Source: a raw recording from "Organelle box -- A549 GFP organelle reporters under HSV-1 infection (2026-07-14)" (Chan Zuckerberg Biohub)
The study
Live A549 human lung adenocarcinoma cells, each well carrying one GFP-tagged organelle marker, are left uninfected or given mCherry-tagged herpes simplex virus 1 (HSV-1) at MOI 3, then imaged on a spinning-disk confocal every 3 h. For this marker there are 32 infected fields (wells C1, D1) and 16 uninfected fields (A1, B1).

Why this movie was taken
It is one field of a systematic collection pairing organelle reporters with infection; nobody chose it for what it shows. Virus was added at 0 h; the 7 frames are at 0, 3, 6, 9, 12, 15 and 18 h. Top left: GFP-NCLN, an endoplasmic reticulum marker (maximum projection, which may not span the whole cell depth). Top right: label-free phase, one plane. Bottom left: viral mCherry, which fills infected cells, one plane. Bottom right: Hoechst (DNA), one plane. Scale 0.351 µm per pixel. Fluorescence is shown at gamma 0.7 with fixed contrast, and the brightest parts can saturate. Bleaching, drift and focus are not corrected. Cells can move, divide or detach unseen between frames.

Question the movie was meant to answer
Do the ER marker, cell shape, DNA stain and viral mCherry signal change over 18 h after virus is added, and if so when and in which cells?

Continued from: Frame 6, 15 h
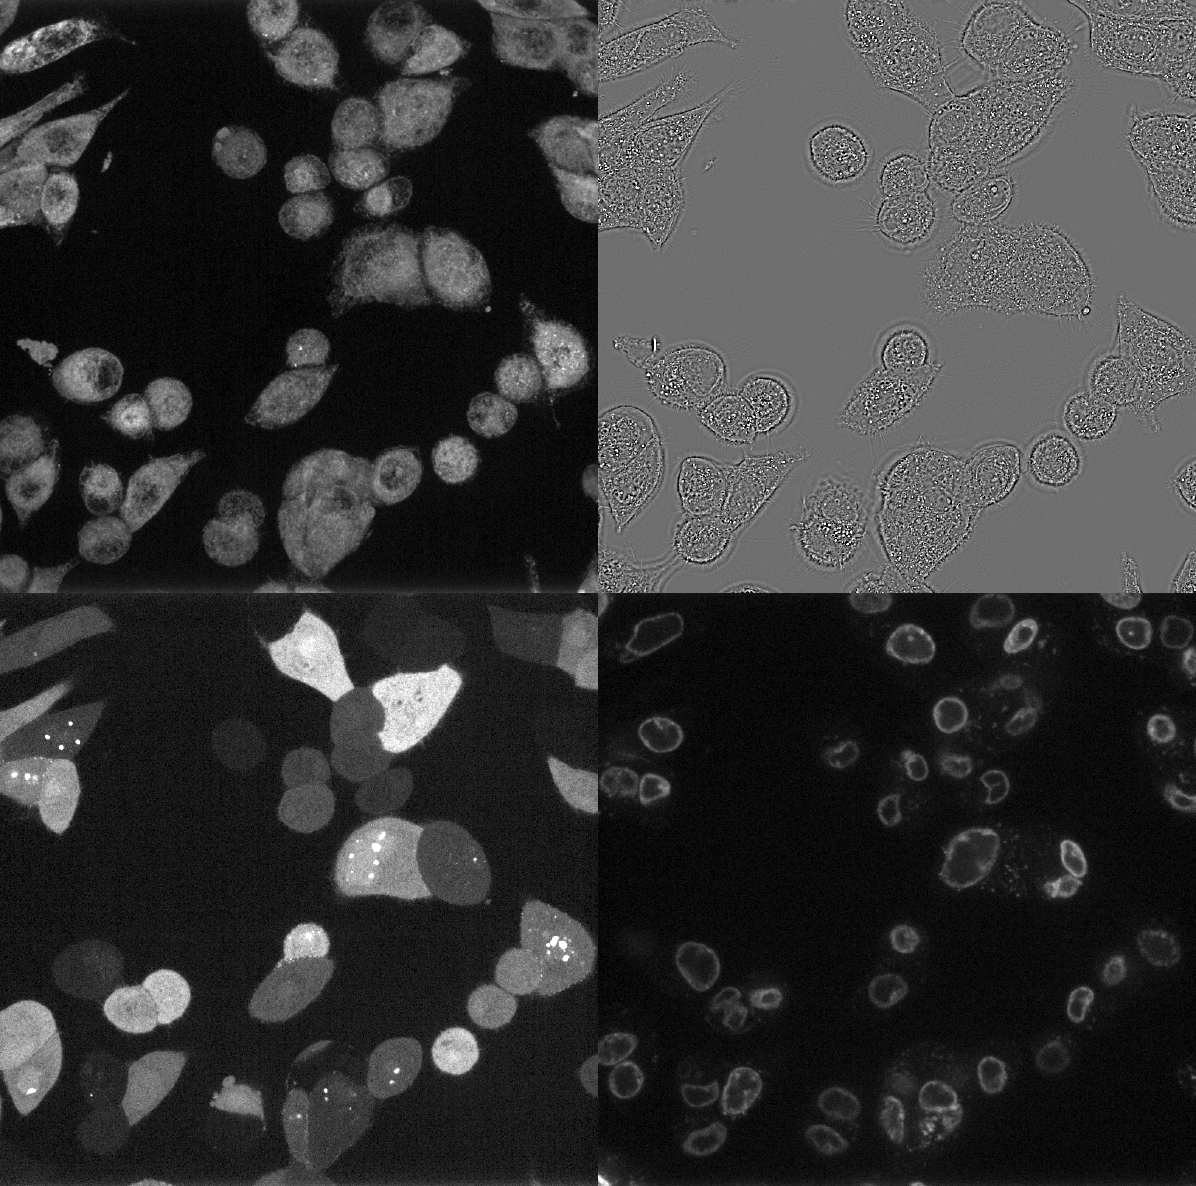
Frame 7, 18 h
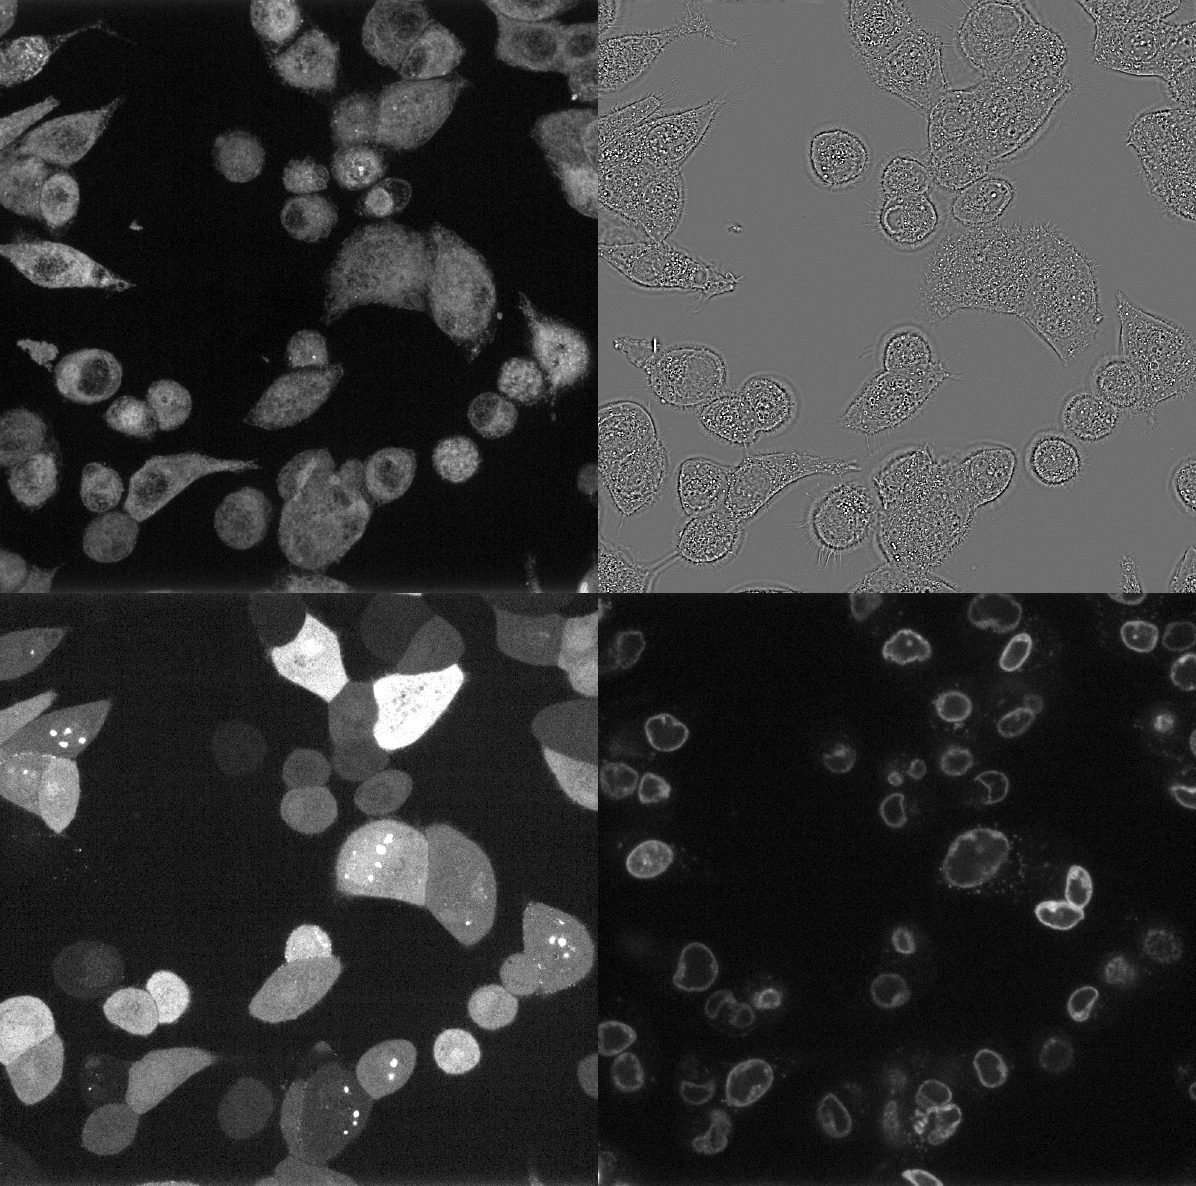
Infection is now nearly field-wide but still not synchronous, and a newcomer provides an internal comparison. A spindle cell that has migrated in beside the left-hand cells has essentially no mCherry, and its nucleus is filled with textured chromatin while its neighbours' nuclei are rimmed. This strengthens the link between viral expression and chromatin displacement, although it is only one cell. Whether it escaped infection or is simply late is unknown.

The central cell's neighbour has brightened and spread into a point. It has one outline, even mCherry and two abutting rimmed nuclei. Because those nuclei sat in two separate cells until 12 h, fusion of the neighbour with the adjacent ball is more likely than failed division, and engulfment or overlap fits the single outline less well. Its sharp mCherry border with the central cell shows that those two have not merged.

Of the pair that had come apart by 15 h, the bright blebbing cell is gone and only one moderately positive ball remains, so the blebbing cell probably died or detached. Nuclear foci persist in the left-hand and central cells and have increased in the lower island. Dark vacuole-like spots stand out in the brightest upper cell. Another lower-left cell has extended a long tail, so late infection does not force rounding. The ER mesh persists in positive cells and the newcomer alike.

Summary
HSV-1 turns the A549 nucleus into a viral workshop and depends on the ER for its glycoproteins (known from other work). In this field the cells began as spread islands with no mCherry and textured nuclei (0 h). By 3 h many had retracted or rounded, mostly without detectable reporter; four cells were barely mCherry-positive. Viral expression was clear in about six cells at 6 h, about twenty-five at 9 h, about thirty-four of forty-five at 12 h and nearly all by 15–18 h. Late starters show that most of the unevenness was delay, probably from differences in genome dose, entry or cell state.

Host chromatin withdrew to the nuclear edge, perhaps in one cell by 3 h, in several positive cells at 6 h and in most nuclei by 15 h, probably displaced by replication compartments. mCherry foci appeared over nuclei from 6 h, first in weakly positive cells, and in some cells matured into fewer, larger bodies. The ER remained a mesh, becoming crowded in rounded cells. Some infected cells stayed spread or re-extended, so rounding was neither inevitable nor irreversible. One blebbing positive cell was lost between 15 and 18 h.

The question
This movie, read with three uninfected fields, answers most of it. mCherry rises asynchronously, just detectable at 3 h and clear from 6 h; uninfected fields show none. Rimmed chromatin reaches over half of the measurable nuclei by 15–18 h here and in two other infected fields, against 0–4% in uninfected ones, so it follows infection; the reporter-negative, textured newcomer agrees. Cell shape changes by 3 h, often before the reporter. The ER-covered area falls from 59% to 35% of this field while uninfected islands spread and divide, so retraction follows virus addition, though inoculum effects remain possible at 3 h. Hoechst dims by about half here and by a third to a half in two uninfected fields, so dimming alone is not viral. The ER signal per covered area falls by about 42%, against 17–28% in uninfected fields, where bleaching is a likely cause; rounding beyond the projected depth or loss of the marker could explain the excess. No ER reorganization tracks mCherry from cell to cell.

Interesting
First, some barely mCherry-positive cells have rimmed nuclei, such as the isolated upper cell at 3 h and a large lower-left ball at 15–18 h. The reporter may lag genome replication, or rounding may rearrange chromatin. The mismatch is fairly secure, its cause is not; staining ICP8 and blocking viral DNA polymerase would test it.

Second, the central cell's neighbour has two nuclei in one outline by 15–18 h. Those nuclei sat in separate cells at 9 and 12 h, which favours fusion over failed division, with moderate confidence because sampling is sparse. Membrane labelling, faster imaging and mixing two differently labelled populations would decide.

Third, the reporter-negative newcomer has brighter ER than most neighbours at 18 h, and the field's ER dims more than uninfected fields do. The viral vhs protein degrades cellular mRNA (PMC10317221) and could deplete NCLN, but within this field cells with more mCherry are not dimmer in GFP, which argues against a simple dose effect. My confidence is low; measuring summed GFP through the full cell depth, with a vhs-null virus, would test it.

